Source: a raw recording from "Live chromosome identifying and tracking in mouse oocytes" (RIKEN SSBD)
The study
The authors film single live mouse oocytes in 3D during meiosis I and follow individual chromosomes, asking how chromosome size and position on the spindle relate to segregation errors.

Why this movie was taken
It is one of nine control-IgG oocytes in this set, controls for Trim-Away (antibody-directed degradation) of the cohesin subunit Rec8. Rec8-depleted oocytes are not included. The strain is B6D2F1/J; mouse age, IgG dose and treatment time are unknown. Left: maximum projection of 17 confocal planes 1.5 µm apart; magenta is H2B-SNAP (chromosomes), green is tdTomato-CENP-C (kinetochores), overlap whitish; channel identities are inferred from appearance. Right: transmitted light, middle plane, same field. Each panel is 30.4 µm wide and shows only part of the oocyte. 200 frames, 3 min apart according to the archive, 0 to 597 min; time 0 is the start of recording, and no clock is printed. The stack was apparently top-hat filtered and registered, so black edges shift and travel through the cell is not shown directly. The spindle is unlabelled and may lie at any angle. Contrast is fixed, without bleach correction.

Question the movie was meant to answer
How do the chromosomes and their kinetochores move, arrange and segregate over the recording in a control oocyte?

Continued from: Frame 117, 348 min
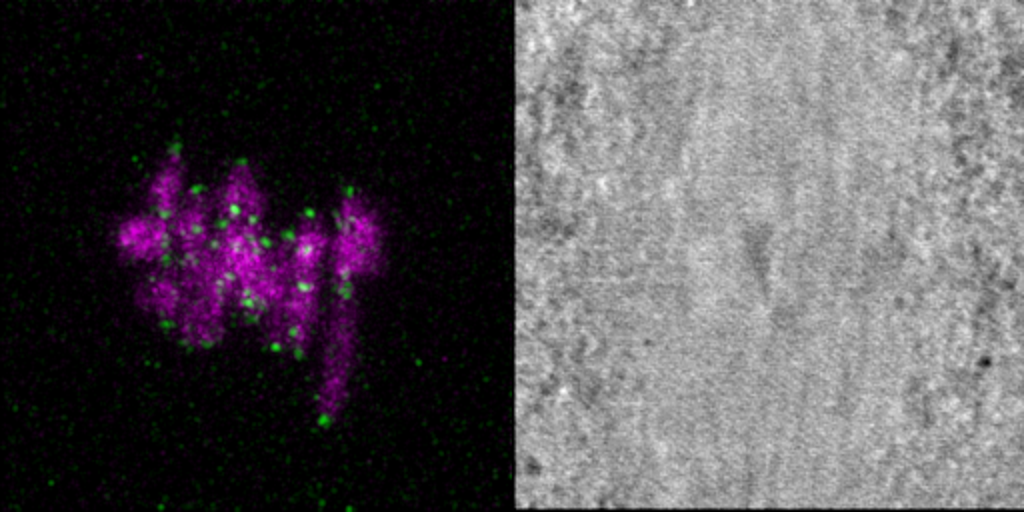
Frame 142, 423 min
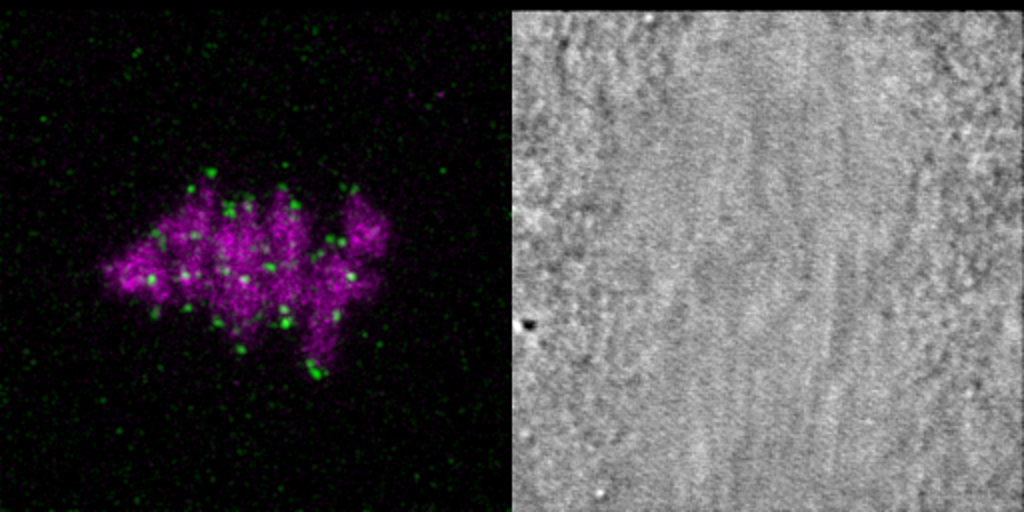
The oocyte is holding a metaphase I-like state: its bivalents stay in a band under opposing poleward pulls, and off-centre ones are being drawn back in, without anaphase. An upper and a lower-left bivalent project at 360 min and are back in the band by 372 min. A central bar reaches downward at 384 min and is largely recovered by 399 min, when an upper-left one juts out, then retreats by 411 min. The lower-right projection lasts far longer, receding mainly from 411 to 423 min as axial spread falls from about 14 to 12 µm (16–17 µm at 348 min).

That projection cannot be traced confidently as one bivalent. Two bars lie there at 360 min, and an extra CENP-C focus sits about 2 µm from its tip at 372–384 min, so overlapping bivalents now seem likelier than I allowed.

Chromatin juts sideways from both band ends, largely without CENP-C at its tips, probably arms pushed out of the spindle while kinetochores stay engaged. CENP-C foci still line both faces, so homologs probably remain joined by crossovers and arm cohesin.

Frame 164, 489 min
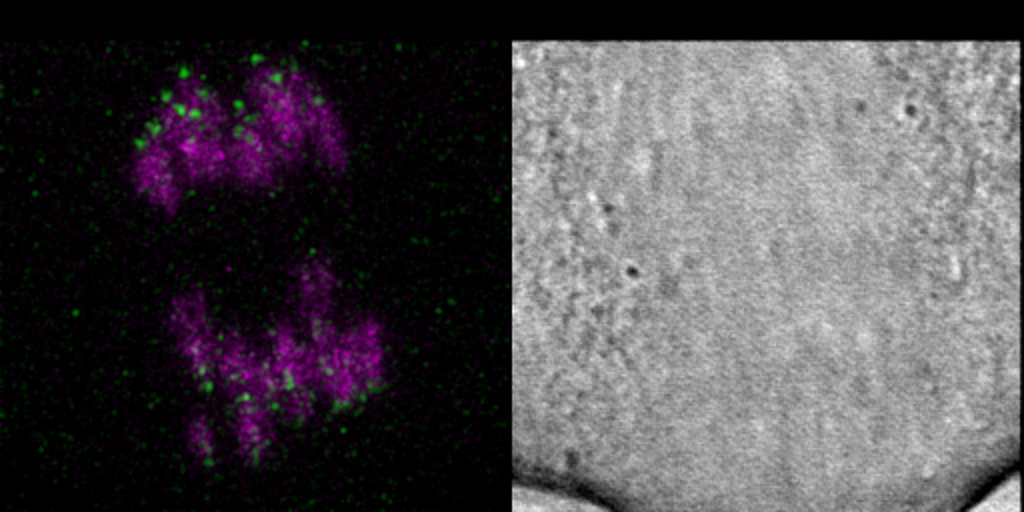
The oocyte has entered anaphase I, with its homologs separating to opposite spindle poles. Until 483 min it holds metaphase: a lower-left bivalent juts out at 435–456 min and returns, and the lower-right projections largely shorten by 477 min. The band is then compact except for one upper-right projection tipped with CENP-C, which still juts out at 483 min.

By 486 min the whole band has broadened along the spindle axis from about 12 to 15 µm, its two kinetochore-lined faces moving apart while chromatin still fills the middle. By 489 min there are two chromosome sets, centres about 14 µm apart, so homologs part within about 6 min. Such synchrony fits APC/C activation freeing separase to cleave arm Rec8, though neither is shown. In both sets CENP-C foci lie on average 1.3–1.7 µm toward the pole and arms trail, as poleward pulling predicts, although the lower set's foci are dimmer. No chromatin bridges the gap, and both sets are in view with nearly equal projected H2B-SNAP signal. That argues against a gross imbalance, but the chromosomes cannot be counted. A lower-set arm trails toward the midzone.

The cell edge enters view from 456–468 min and now lies near the lower set, so the spindle has probably migrated toward the cortex, where a polar body could form.

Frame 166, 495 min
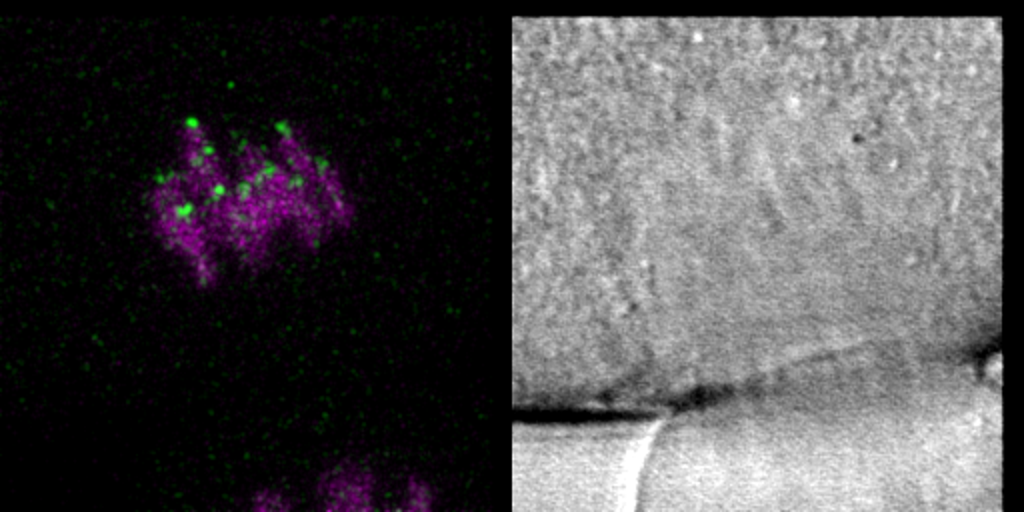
The oocyte is carrying anaphase I into polar body formation: the homolog sets keep separating while the cortex bulges outward and begins to pinch behind the lower one. By 492 min the set centres are about 17 µm apart, and the chromatin-free gap grows from about 2.5 µm to 7 µm, then to 10–11 µm at 495 min. Spindle elongation probably dominates, with the outgrowing cortex perhaps helping to carry the lower set.

In transmitted light, notches flank a bulge about 20 µm wide at 492 min. By 495 min an oblique boundary spans its base, and the lower set's visible part lies beyond it. This is probably an actomyosin furrow seen in or near one plane, so a completed cut is not shown.

The upper set stays in the oocyte, with CENP-C foci still leading on several chromosomes and arms trailing. No chromatin lags in the gap, but the lower set is partly out of view, so equal segregation cannot be confirmed.

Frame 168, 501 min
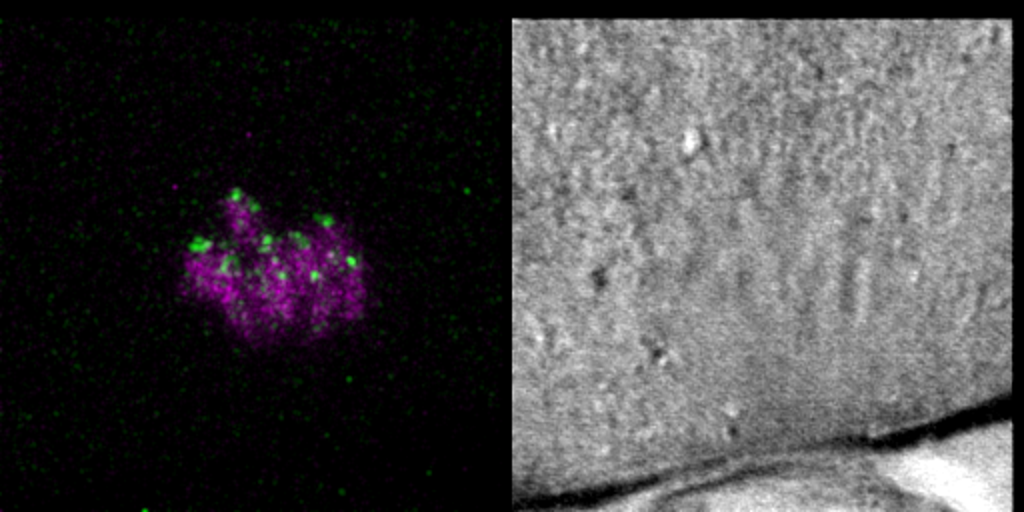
The oocyte is pinching off the first polar body, while the homolog set it keeps has stopped moving away from the cortex and is drawing together. At 498 min the polar body has a rounder outline, with clefts opening on both sides. By 501 min its visible contact with the oocyte has narrowed from about 19 µm to roughly 10–13 µm, and a dark boundary now runs across its base. Actomyosin constriction and rounding of the small cell probably cause this. A midzone bridge in another plane could remain, so completed abscission is not shown.

The retained set stays about 10 µm from this boundary throughout, so its poleward movement has probably ended. Its trailing arms no longer jut out separately and its inner face is smoother, as expected if arms catch up with their kinetochores. CENP-C foci still lie mainly on the side away from the polar body. No chromatin lags in the visible gap, but the polar body's set has left view, so segregation cannot be checked there.

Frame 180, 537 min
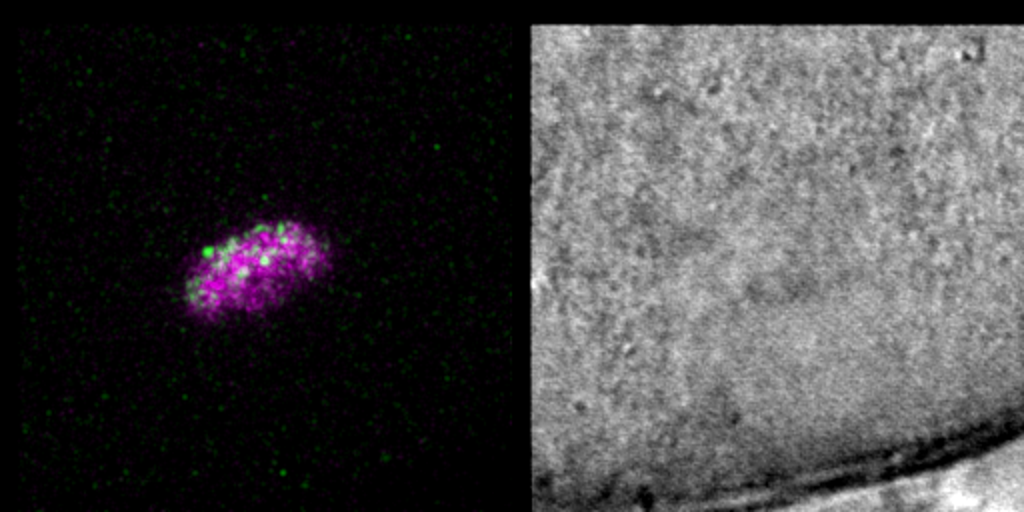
The retained chromosome set is drawing into one compact mass after anaphase I, as the midzone of the spindle probably breaks down or reorganises. A chromosome projecting from the poleward face persists at 507 min but has joined the group by 513 min. Most compaction is over by about 519 min. The set then tilts and bends somewhat, and by 537 min it measures about 9 by 4–5 µm, down from roughly 11 by 9 µm. Loss of poleward pull, arms drawing together, or mutual chromosome adhesion could each contribute.

The set stays roughly 10–12 µm from the cortex, with most CENP-C foci still on its far side, so the kinetochores largely keep their anaphase orientation. Streaks running toward the cortex fade after 507 min, but the cytoplasm there stays granule-poor, so spindle material may remain.

No smooth nucleus forms around the chromatin, consistent with oocytes normally entering meiosis II without an interphase. No second metaphase plate is evident. The polar body is mostly out of view, so abscission remains unconfirmed.

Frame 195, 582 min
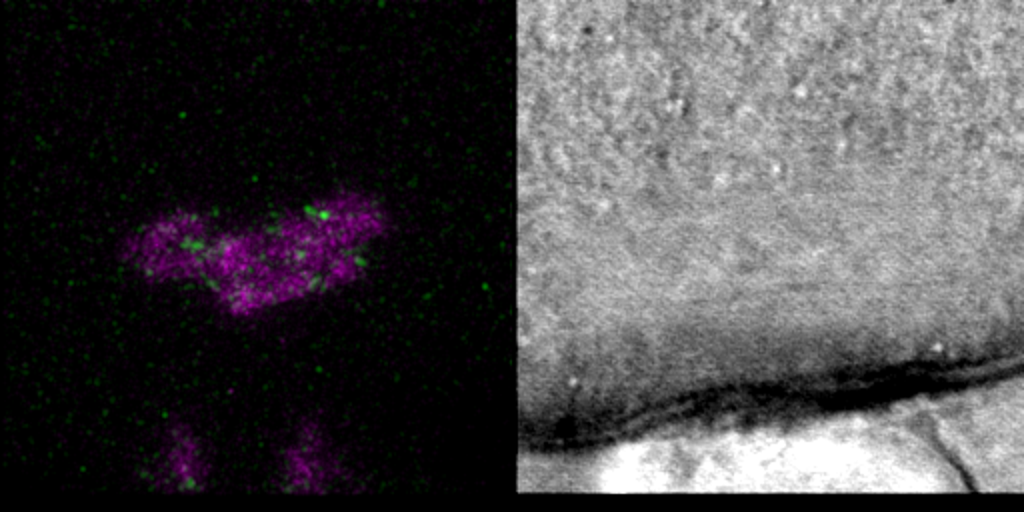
The oocyte is probably building its meiosis II spindle, because the compact chromosome set is reopening and spreading parallel to the cortex. Until 558 min the set only rounds up, to about 8.5 by 6 µm, while its CENP-C foci begin to leave the far side. It then lengthens to 10 µm by 567 min and about 17 µm by 576 min. By 582 min it is an irregular band about 16 µm long with foci scattered through it, so the shared anaphase orientation is lost. Arched streaks at 558 min give way to streaks along the cortex, which suggests chromosomes drawn out along a bipolar microtubule array lying there. This resembles early prometaphase II, with no metaphase plate yet.

From 567 to 582 min the set's distance from the cortex falls from about 13 to 8 µm, perhaps through actin-driven positioning. Two chromatin patches beyond the cortex are probably the polar body's set, itself loosened or cut off by the field's edge. A continuous boundary separates the two, but completed abscission is still not shown.

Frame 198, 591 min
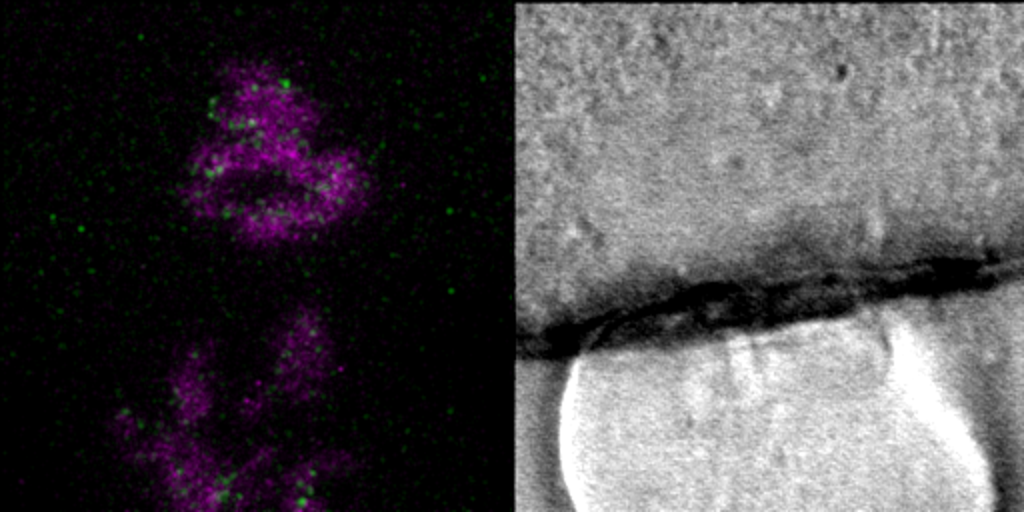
The oocyte's retained chromosomes are still rearranging rather than lining up for metaphase II, as expected of early prometaphase II. By 585 min the band splits into finger-like masses on one side, and by 588 min it has shortened from about 16 to 13 µm while widening away from the cortex. By 591 min it is a ring around a chromatin-poor space about 5 µm long, with a lobe on the far side. CENP-C foci remain scattered, some along the ring, with no shared orientation. The chromosomes may be surrounding an unseen microtubule mass, as I inferred in meiosis I, or a rotating spindle may now show its chromosomes more end-on. Either way, the cortex-parallel bipolar array I suggested at 582 min was not a settled arrangement.

The set's centre stays about 8–9 µm from the cortex, so its approach has paused. More of the polar body is now visible, and its chromatin lies in several separated masses with CENP-C foci, which favours genuine loosening over cropping. Equal segregation still cannot be checked, nor completed abscission.

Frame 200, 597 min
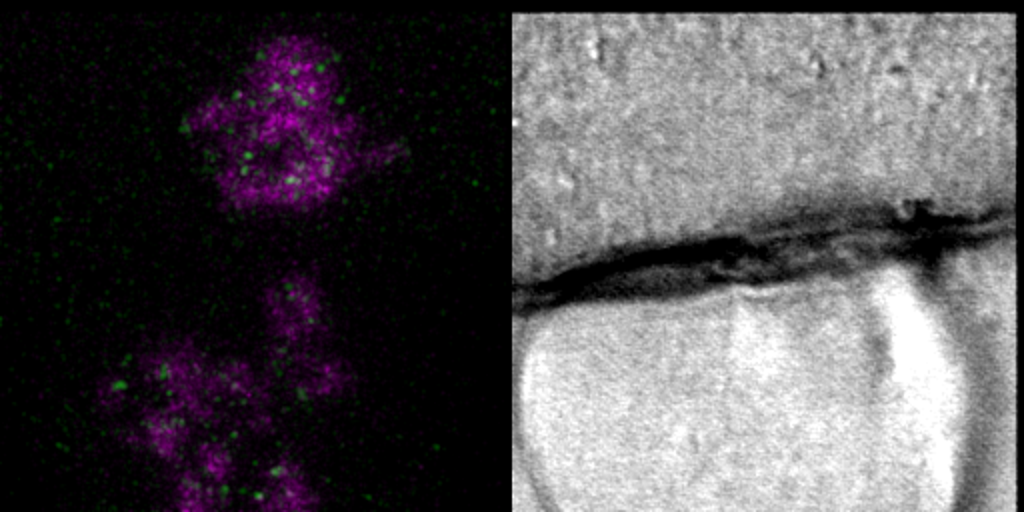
The retained chromosomes are still in what is probably early prometaphase II when the recording ends, rearranging without forming a plate. The ring closes in within 6 min: its chromatin-poor centre shrinks from about 5 to 2 µm, while the whole set stays about 10 µm across. By 597 min a thin projection about 3 µm long, with CENP-C signal near its tip, extends from one side, so one chromosome is probably being pulled or pushed out. CENP-C foci remain scattered. Such quick closure suggests the ring was a passing arrangement or viewing angle, which weakens the idea of chromosomes surrounding a stable microtubule mass.

The set's centre stays about 8 µm from the cortex. In the polar body, chromatin remains in several separate masses with CENP-C foci, so its set is dispersed, not gathered on a spindle. A continuous boundary divides the two cells, but abscission and equal segregation remain unconfirmed.

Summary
The oocyte resumes meiosis, losing its nuclear envelope and most of its nucleolus between about 51 and 60 min, probably under Cdk1. Chromatin leaves the nucleolar remnant by 78 min and resolves into bivalents, which spread by 111 min. From about 115 to 216 min they mostly surround a shared centre with CENP-C-marked kinetochores facing inward, probably around an unlabelled microtubule mass. That inward preference is lost by 219–225 min, and by 237 min several bivalents stretch in parallel, which suggests that homologs are being pulled toward opposite poles. Bivalents congress by 273 min into a metaphase I-like band, kept until 483 min despite repeated excursions, while crossovers and arm cohesin probably hold homologs together.

The band broadens at 486 min and has become two chromosome sets by 489 min, as expected after separase cleaves arm Rec8. The cortex bulges by 492 min and pinches toward a polar body by 501 min. The retained set compacts, mostly by 519 min, without forming a nucleus. It reopens from 558 to 582 min and is still unaligned, probably in early prometaphase II, at 597 min.

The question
The movie answers this partly. It clearly shows the sequence in this oocyte: kinetochores face inward (about 115–216 min), several bivalents stretch along one axis (237–255 min), bivalents congress (255–273 min), individual ones leave the band and return (285–468 min), and homolog sets separate (483–489 min, then farther by 495 min). In both sets kinetochores lead and arms trail. No chromosome visibly lags in the gap.

It cannot show whether segregation was equal. The two sets have nearly equal projected H2B-SNAP signal at 489 min, which argues only against a gross imbalance. Bivalents overlap in projection, all 20 were never counted, and the polar body's set is partly out of view from 492 min. Biorientation and spindle geometry are inferred. One control oocyte cannot show what Rec8 loss changes; that needs 3D tracks from both groups.

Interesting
First, kinetochores stay mostly inward for about 100 min, then bivalents align within about 50 min. Spindle bipolarisation may limit the timing of biorientation. In other mouse oocytes a spherical spindle elongates through KIF11 (kinesin-5) sliding and stretches the bivalents, and halving the KIF11 gene dose leaves outer bivalents unstretched (PMC12457643). I am confident of the arrangement, less of the cause here. Labelling microtubules and tracking each bivalent's radial position would test whether inner ones stretch first.

Second, a CENP-C-tipped projection still juts from the band at 483 min, yet homologs are parting by 486 min. The checkpoint may tolerate an off-centre bivalent, or both its kinetochores may already have been satisfied. Other work disagrees on the threshold: one paper notes that rare misaligned bivalents do not affect the first division (PMC3898714), while a single bivalent delayed anaphase in half-sized oocytes (PMC3220673). My confidence is low. 3D tracking with Mad2 and securin reporters would show whether that kinetochore was still signalling.

Third, after anaphase the retained set compacts, spreads to about 16 µm about 80–90 min after homologs separate, then forms a ring that closes within 6 min. In two other control oocytes a compacted set also reopened some 80–90 min after separation, so this delay may be a regular step before prometaphase II. The polar body's chromatin is dispersed by 591 min, and the two cells may differ in their ability to organise a spindle, but that comparison is tentative. Imaging tubulin and both complete cells for longer would test it.

